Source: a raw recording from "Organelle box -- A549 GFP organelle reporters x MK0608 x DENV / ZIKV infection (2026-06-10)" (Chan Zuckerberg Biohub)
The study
Live A549 human lung adenocarcinoma cells carrying one GFP organelle marker and one mCherry virus reporter are filmed with or without dengue or Zika virus, in DMSO or MK-0608, an inhibitor of viral genome replication.

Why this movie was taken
It is one of nine fields of the uninfected, 30 uM MK-0608 condition, a drug-only control for the Zika wells; fields of one well may overlap. Top left: GFP-SEC61B (endoplasmic reticulum), maximum projection that may miss part of the cell depth. Top right: label-free phase, one plane. Bottom left: mCherry pAL17, a ZIKV translocation sensor; from general knowledge, such sensors are anchored in the endoplasmic reticulum and move into the nucleus when cut by viral protease. Bottom right: merge, GFP green, mCherry magenta. Spinning-disk confocal, 0.352 µm per pixel; four frames at 0, 6, 12 and 18 h after the first, so events between frames are unseen. Contrast is fixed, gamma 0.7; bright parts can saturate. Bleaching, drift and focus are uncorrected.

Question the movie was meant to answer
Without virus but with the drug, how do the endoplasmic reticulum marker, the sensor's distribution and the cells look over 18 h, and does anything change?

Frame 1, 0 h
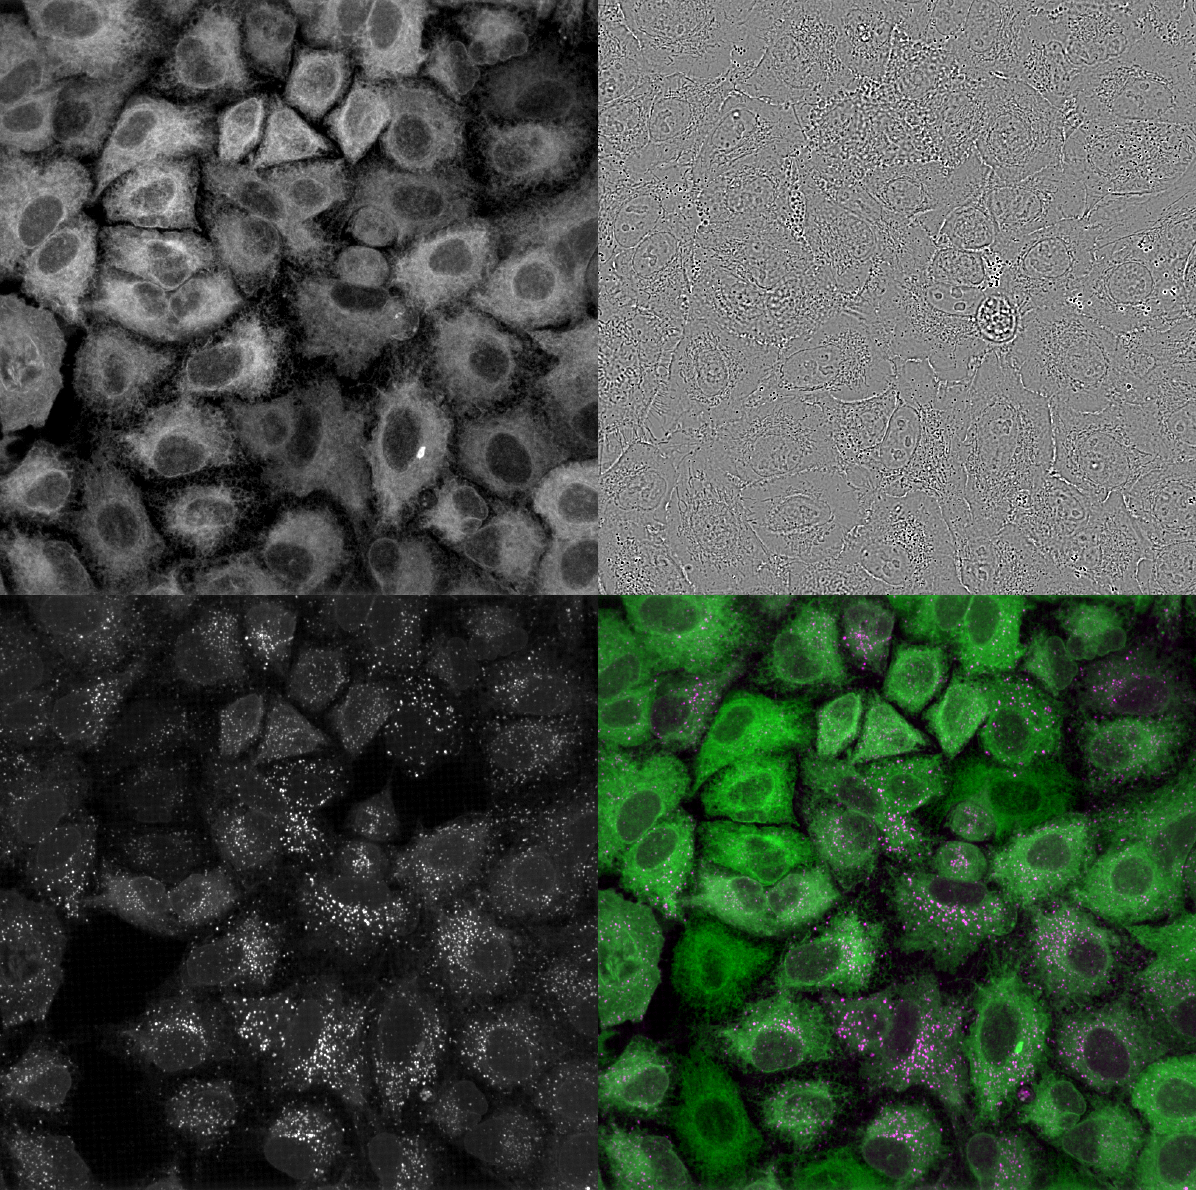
These are A549 lung epithelial cells in a nearly confluent layer, uninfected but exposed to MK-0608, a nucleoside analogue that blocks the viral RNA polymerase. SEC61B, a translocon subunit, marks the endoplasmic reticulum, where secretory and membrane proteins are made and where flaviviruses would build replication sites. The sensor should stay ER-anchored unless viral protease cuts it, so without virus this well tests whether the drug or time alone disturbs the ER, releases the sensor or harms cells.

At the start the ER looks ordinary: SEC61B outlines nuclear envelopes, is dense around nuclei and thins into a peripheral network, leaving nuclear interiors dark. One cell holds a compact, very bright SEC61B body beside its nucleus, perhaps ER stacked by overexpression. Some nuclei are already lobed.

The sensor forms many puncta, often clustered beside the nucleus, plus a faint haze. The puncta are probably lysosomes, where mCherry keeps its fluorescence (PMC3931630), but no lysosome marker confirms this. The haze is about as strong over nuclei as over cytoplasm, whereas SEC61B drops to about half there, so a little diffuse sensor probably sits in nuclei without any protease. Cleavage would have to show as a rise above this baseline, and no nucleus stands out. Expression varies widely, and some SEC61B-positive cells have almost no sensor, so they cannot report cleavage.

The layer is cycling. One cell at the edge of the field has no rounded nuclear envelope; its ER forms bright strands around dark, irregular patches that are probably chromosomes, so it is probably in mitosis. Most others are flat with intact nuclei; one rounded, vesicle-filled body is probably a dying cell.

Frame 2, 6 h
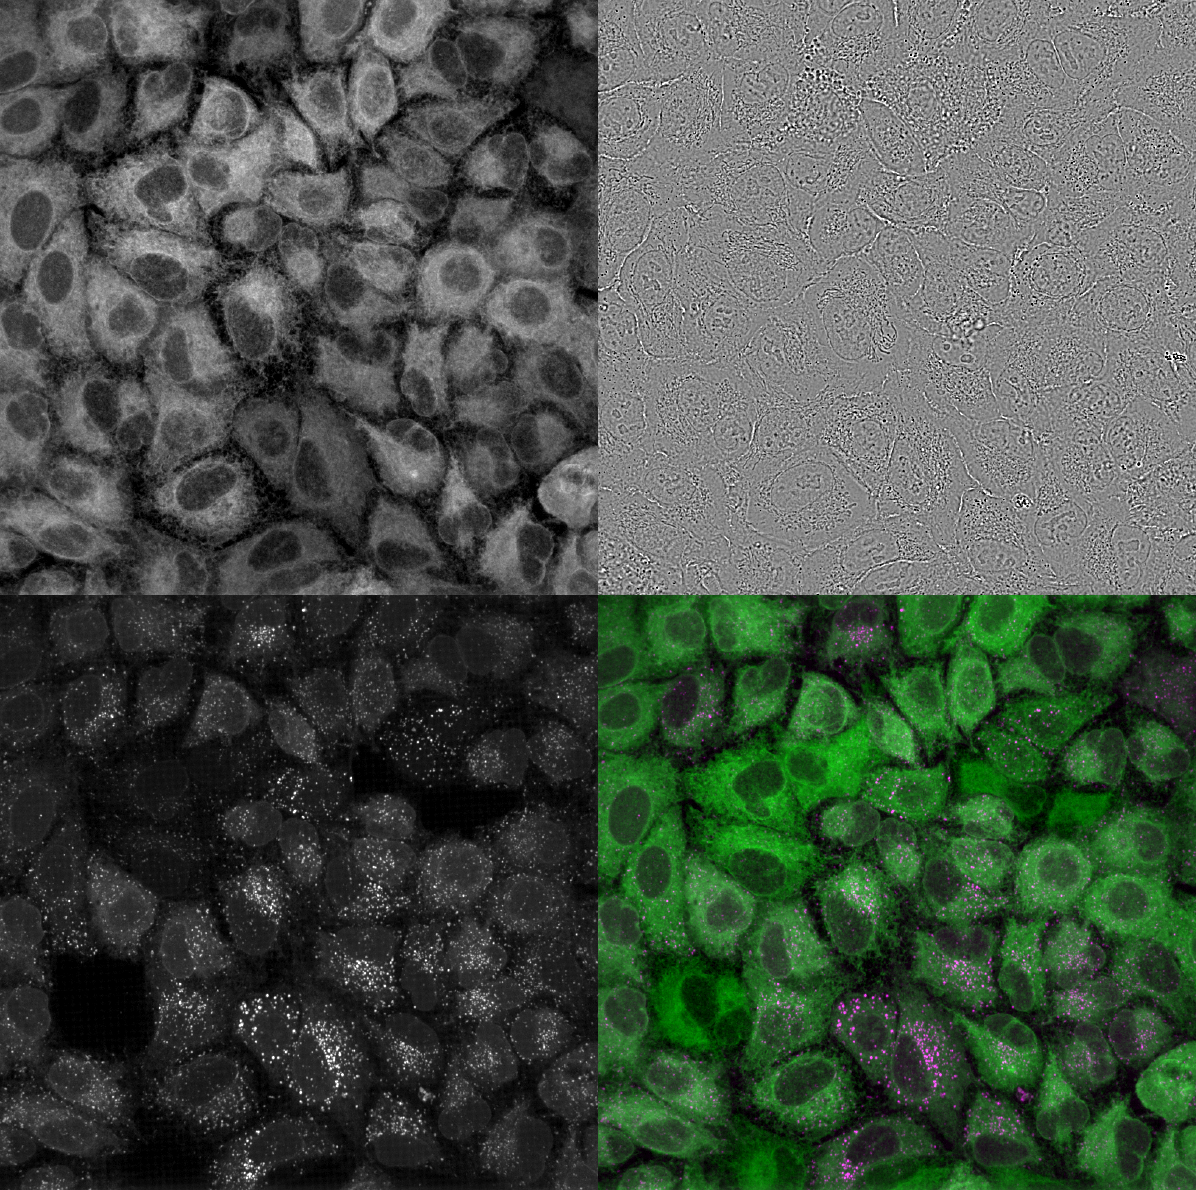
The monolayer stays healthy and keeps growing through six hours in MK-0608: countable nuclei rise from about 56 to about 67, cells sit closer together and many are smaller. Division probably explains most of this. Where one sensor-poor, SEC61B-positive cell lay in the upper right there are now two such cells, and its puncta-bearing neighbour seems to have become a similar pair. A bright, rounded-up cell at the edge of the field has no nuclear rim and has ER strands around dark, irregular masses, probably chromosomes, so entry into mitosis continues under the drug. Migration could still contribute.

SEC61B outlines nuclear envelopes in the other cells and fills a continuous reticulum, giving no sign of collapse or vacuolation. The compact bright SEC61B body has been replaced by a dimmer spot of roughly half its area about 10 µm away, in a smaller cell with an indented nucleus. The body may have shrunk and moved with its cell or with a daughter, but a different cell is possible.

The sensor remains in puncta, with its diffuse part still about equal over nucleus and cytoplasm and no strong nuclear accumulation. Two neighbours keep their coarse puncta, suggesting these are long-lived stores. The rounded vesicle-filled body is gone, leaving only small fragments nearby, consistent with one isolated death rather than spreading toxicity.

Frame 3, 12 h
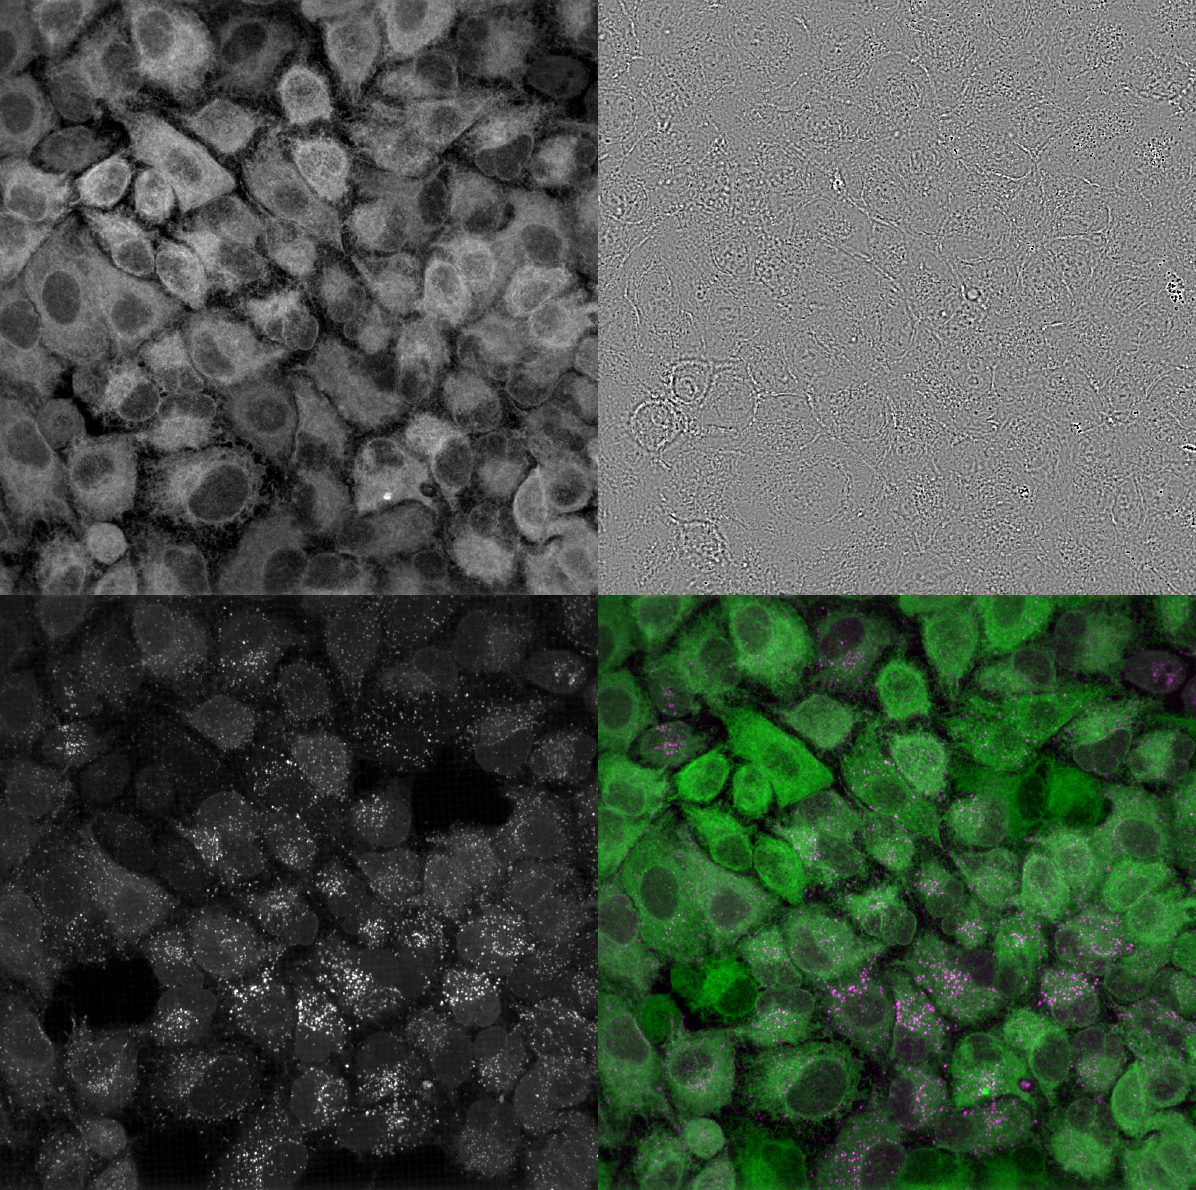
The layer keeps proliferating in MK-0608, with no sign that the drug stops division by 12 h; countable nuclei have risen from about 67 to nearly 80. The clearest case is a sensor-poor, strongly SEC61B-positive group left of centre: three broad cells at 6 h are now five, one still large and four small, as if two had divided. Their shared expression pattern suggests a clone, though these particular mitoses fell between frames. Crowding has made many cells more compact.

SEC61B remains reticular and rims the nuclei. The small SEC61B spot persists, now brighter, in what is probably the same cell, favouring a stable ER aggregate carried along over dispersal.

The sensor stays punctate, without strong nuclear accumulation. Coarse puncta now occupy a cluster of several cells where two stood out, which would fit daughters inheriting the stores, but other puncta-rich cells already lay close by, so migration could also explain it.

Near the lower left, in the sensor-negative patch that held two nuclei, two similar rounded cells now touch each other beside a flat third cell. This fits two sisters that have just divided and not yet re-spread, although detachment would also round cells. A separate small round cell there, with even SEC61B, no dark nucleus and sensor puncta, could be dividing or dying. Phase looks softer, probably from focus, so fine damage cannot be excluded.

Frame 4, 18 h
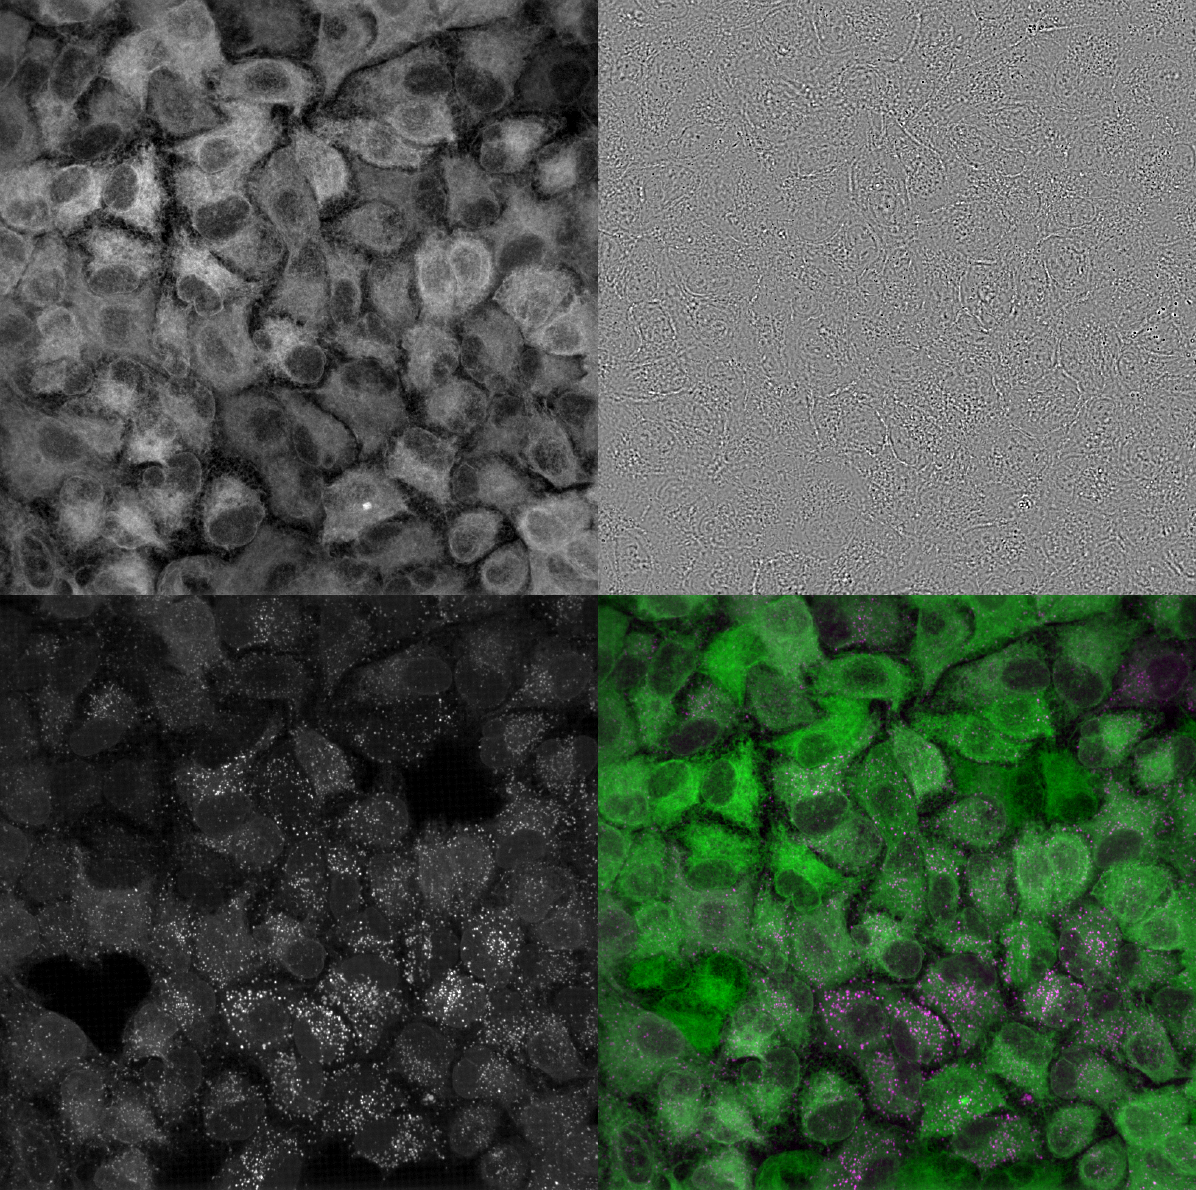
The uninfected layer completes 18 h in MK-0608 intact, with cells now mainly spreading and rearranging within a confluent sheet. The compact, strongly SEC61B-positive cells left of centre give way to broader ones with clear nuclei and extended ER, as expected if recent daughters had re-spread. The rounded lower-left cells are gone without obvious debris. The sensor-negative patch there, with three cells at 12 h, still holds about three, now broad and SEC61B-rich, and its gap has closed. That supports re-spreading after division rather than death, though loss between frames remains possible.

SEC61B still rims nuclei and fills a reticulum. Its bright spot stays in apparently the same cell, supporting a stable aggregate. Some nuclei are lobed or sit beside small round dark bodies, perhaps micronuclei or vacuoles; lobing has been present since 0 h, so it is not a late effect of time in the drug.

The sensor remains punctate, and its diffuse part is still about as strong over nuclei as over cytoplasm, with no rise from 0 h. Thus neither drug nor time visibly mimics protease cleavage, although subtle effects cannot be judged without DMSO cells.

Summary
SEC61B marks the ER, the membrane system in which the sensor should stay anchored until viral protease releases a nuclear fragment. MK-0608 targets the viral polymerase, so uninfected cells should offer no protease and little for the drug to act on.

At 0 h, flat A549 cells form a nearly confluent layer with reticular ER, rimmed nuclei and a largely punctate sensor. By 6 h the cells are more numerous and compact; one sensor-poor cell has apparently become two. By 12 h a strongly SEC61B-positive group has grown from three cells to five, and in a sensor-negative patch at the lower left two rounded cells touch, probably new sisters. By 18 h both groups have spread, leaving no obvious debris. Countable nuclei rise from about 56 to 67 to nearly 80 over the first 12 h. Division probably explains most of this: a probable mitotic cell, without a nuclear rim, lies at the edge of the field at 0 h and another at 6 h. Migration may contribute. One rounded, vesicle-filled body at 0 h, probably a dying cell, has left only fragments by 6 h. ER organization and sensor pattern persist throughout.

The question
Partly answered. All four frames show SEC61B in a continuous reticulum with nuclear rims, without collapse or widespread vacuolation. The sensor stays in puncta and a faint haze. The haze is about as strong over nuclei as over cytoplasm from the first frame to the last, a baseline that does not rise, so neither drug nor time visibly mimics cleavage. By contrast, nuclei become plainly sensor-bright in a Zika-infected DMSO field of the same experiment. Sensor-poor cells cannot report cleavage. What changes is cell number and packing, clearest from 0 to 12 h, then spreading at 18 h; there is no widespread death.

This movie alone cannot show whether MK-0608 slows division or subtly alters the ER. Uninfected DMSO fields from another well look broadly similar, with reticular ER and a punctate sensor, but a few fields cannot exclude a small effect. Softer phase at 12 and 18 h limits judgement of fine damage.

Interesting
First, coarse sensor puncta stand out in about two neighbouring cells at 0 and 6 h but in several by 12 and 18 h. Daughters may inherit long-lived lysosomal stores of mCherry, which keeps its fluorescence in lysosomes (PMC3931630), but other puncta-rich cells lay close by. Confidence is moderate for persistence and low for lysosomes or inheritance. Lysosomal dyes, LAMP1 staining and frames every 10 minutes would test this.

Second, a compact SEC61B body of roughly 10 µm² beside one nucleus at 0 h is replaced by a spot of about 4 µm² at 6 h, which is brighter and about 7 µm² at 12 and 18 h in apparently the same cell. It could be stacked ER or a protein aggregate that was remodelled. Confidence is moderate for one lineage and low for its nature; correlative electron microscopy, photobleaching and full z-stacks would help.

Third, several nuclei are lobed or lie beside small round dark bodies, with lobing present from 0 h. Lobed nuclei also occur in an uninfected DMSO field, which suggests ordinary A549 irregularity; the bodies could be micronuclei or vacuoles. DNA and lamin staining with blinded counts in DMSO and MK-0608 would decide.

